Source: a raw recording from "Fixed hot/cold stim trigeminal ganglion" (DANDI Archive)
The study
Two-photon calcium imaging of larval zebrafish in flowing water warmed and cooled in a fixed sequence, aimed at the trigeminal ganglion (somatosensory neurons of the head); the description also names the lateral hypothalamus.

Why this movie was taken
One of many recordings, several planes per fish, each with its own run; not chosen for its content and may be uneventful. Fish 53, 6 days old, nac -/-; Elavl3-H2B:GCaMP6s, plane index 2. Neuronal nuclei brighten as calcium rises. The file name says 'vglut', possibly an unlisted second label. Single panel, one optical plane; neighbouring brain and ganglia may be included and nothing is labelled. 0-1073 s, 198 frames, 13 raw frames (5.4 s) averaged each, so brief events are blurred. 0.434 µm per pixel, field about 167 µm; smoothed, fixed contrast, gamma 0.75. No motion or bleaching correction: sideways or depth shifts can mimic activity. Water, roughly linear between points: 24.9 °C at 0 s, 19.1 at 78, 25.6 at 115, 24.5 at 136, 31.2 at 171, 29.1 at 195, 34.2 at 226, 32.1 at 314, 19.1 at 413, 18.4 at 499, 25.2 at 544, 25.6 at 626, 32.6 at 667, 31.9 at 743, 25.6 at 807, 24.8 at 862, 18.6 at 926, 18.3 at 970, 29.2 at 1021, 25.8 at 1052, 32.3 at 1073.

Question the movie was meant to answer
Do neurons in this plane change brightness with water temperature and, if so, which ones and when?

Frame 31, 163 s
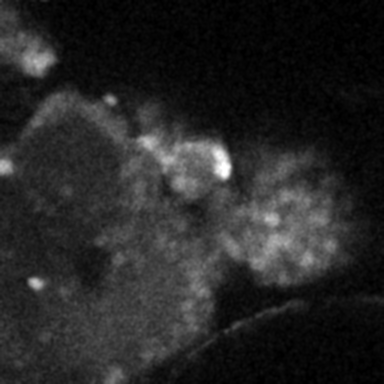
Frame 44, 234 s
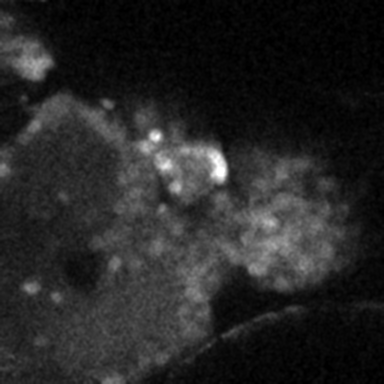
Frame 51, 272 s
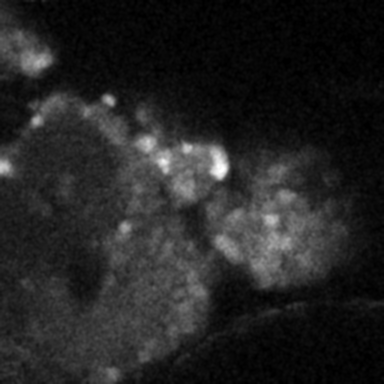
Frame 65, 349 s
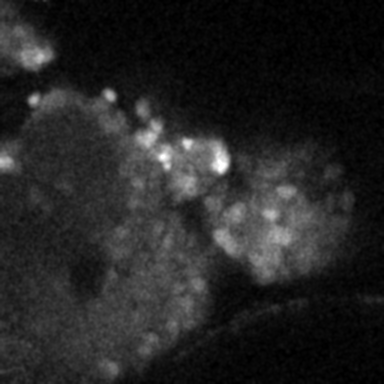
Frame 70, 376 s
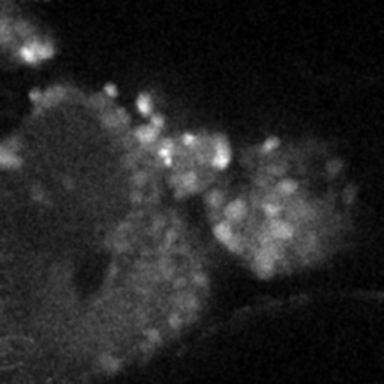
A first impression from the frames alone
One neuron follows warmth for minutes and outlasts it by tens of seconds. This nucleus brightens in each warm period (about 169-387 s, 660-855 s, and again from 1013 s to the end) and is dim in each cold one. It stays bright well after the water starts to cool, and it holds its brightness while the plane shifts several times. In my earlier measurement its brightness correlated 0.92 with temperature smoothed over about a minute and not with focal depth. The ganglion beside it only bursts. A tonic, slowly adapting warm sensor is one reading; a cell integrating warm input over about a minute, possibly a central neuron, is another. Nuclear GCaMP6s clears over seconds, so sensor decay alone probably cannot explain a lag of tens of seconds.

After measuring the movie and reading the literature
A warmth-tracking cell that fades after a delay
In one larval zebrafish, a nucleus at the same spot beside the brain brightened in the long warm periods of three of three usable recordings and followed the water with a delay of roughly 20-60 seconds, which focus drift explains only in part.

The decisive tests, a calcium-insensitive marker, a volume and the identity of the cell, cannot be run on these files. What is seen is a response and its delay; the cause is untested.

One nucleus, on the brain-facing edge of the cluster between brain and main ganglion, is bright in the long warm periods and dim in the cold (0.45-0.47 against 0.06-0.11). A spot at the same place does this in three of three usable planes of fish 53, recorded in separate runs, and has the strongest correlation with smoothed warmth among the spots listed in each. Smoothed temperature fits better than the raw value in six of six run halves, though barely in two.

Movement is a serious worry. The preparation slides with temperature, and one direction of sliding and one depth component follow temperature smoothed over about a minute, just as the cell does. Depth alone predicts 54-69% of the cell's variance, so the first reader was wrong to set it aside. Yet when frames were paired by the look of the surrounding tissue, with the cell masked out, the hot frame was brighter in 36 of 36 pairs. The pairs are not independent and the matches not perfect, but they make drift alone unlikely.

The delay is less certain than claimed: 60-65 s in plane 2, 20-35 s in plane 3, 25-45 s in plane 0. The near-full brightness late in the 25 °C plateau is found in plane 2 only and is probably helped by focus. With matched surroundings at 25 °C the cell is brighter after warmth than after cold in planes 2 and 0, and unclearly in plane 3. Fish 50 and 79 have warm cells in the comparable cluster, clear and weak, but neither is brighter after warmth. The after-effect is thus a finding in one animal.

Averaging 5.4 s per frame and smoothing by 1.2 pixels cannot create a lag of tens of seconds. The single uncorrected plane can distort it, and clipping flattens plane 3 in 26% of frames.

Short flashes in these movies fade with a median of 5-9 s, but at least 6 of 128 took over 50 s, so slow calcium clearance after minutes of firing remains possible. Filtering before or after the threshold fits nearly equally; integration and clearance cannot be told apart.

The nearest paper opened, PMC10310322, maps heat-responsive brain neurons with the same indicator and covered the trigeminal ganglion poorly. Older key papers on heat circuits and timescales could not be opened. A sustained warm cell is an expected kind; its lag is a lead, not a discovery.

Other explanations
1. Depth or sideways drift alone: about 8%. For: slow dx (0.87) and depth component (0.80), depth predicts half the variance or more. Against: image-matched pairs in 3 of 3 planes.
2. Prompt warm sensor with a threshold, its lag made largely by residual focus change: about 17%. For: plane 3 first half almost lag-free (0.885 unfiltered, 0.904 at 10 s, 0.910 at 20 s); time constant differs by plane. Against: plane 0 within-run match, 6/6.
3. Prompt firing, slow calcium or sensor clearance after long activity: about 30%, overlapping with the main description. For: at least 6 of 128 sharp transients took over 50 s to fall to 1/e; brief events may not predict decay after minutes of firing. Against: medians are 5-9 s, although some of those transients may be focus jumps. Filtering the input fits only marginally better than filtering the output (best R2 0.893/0.881, 0.886/0.860, 0.887/0.880), so the two are not separated.
4. Tissue lagging the water: about 7%. For: dx lags. Against: dy has 0-5 s lag in 3 of 3 planes, though that measures the mount.
5. Direct effect of temperature on the sensor: under 3%. Ganglion mean vs temperature is -0.08, 0.44, -0.37.
6. Central integrator rather than ganglion sensor: cannot tell; the nucleus lies on the border.

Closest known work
Nearest opened: PMC10310322 (passages). Same: indicator, species, heat-responsive neurons. Differs: randomly composed heat sine waves at 0.005-0.075 Hz, a model with 10 s of history, and poor coverage of the trigeminal ganglion by its own account; it notes that nuclear GCaMP6s is slow. Left as new: one cell in this cluster lagging warmth by tens of seconds.
PMC12151342 (passages): zebrafish temperature and motor integration; no such cell in what was read.
PMC4244806 (passages): nuclear GCaMP3 half-decay about 2.2 s after 10 spikes; a different sensor, and it says H2B kinetics had not been thoroughly characterised.
Could not open: PMC5985529, PMC10849091, PMC4669073, PMC3893356. From memory the first describes fast and slow heat-responsive types; a lead, not a test.

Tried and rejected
Isomap depth index: usable for planes 2 and 3, collapsed for plane 0; image matching replaced it. Depth-bin comparison at 25 °C: plane 2 0.580 (n=15) after warm vs 0.228 (n=3) after cold; plane 3 0.315 (3) vs 0.237 (5) and 0.235 (10) vs 0.144 (3), thin counts. Tracked peak: in cold frames it picks up a neighbouring bright dot, so the fixed disk is used. Other fish at 25 °C: fish 50 0.171 after cold, 0.113 after warm; fish 79 0.138 and 0.113. Adding depth to filtered temperature worsened prediction in plane 0 (0.80 vs 0.86) and improved it in planes 2 and 3. First registration script failed.

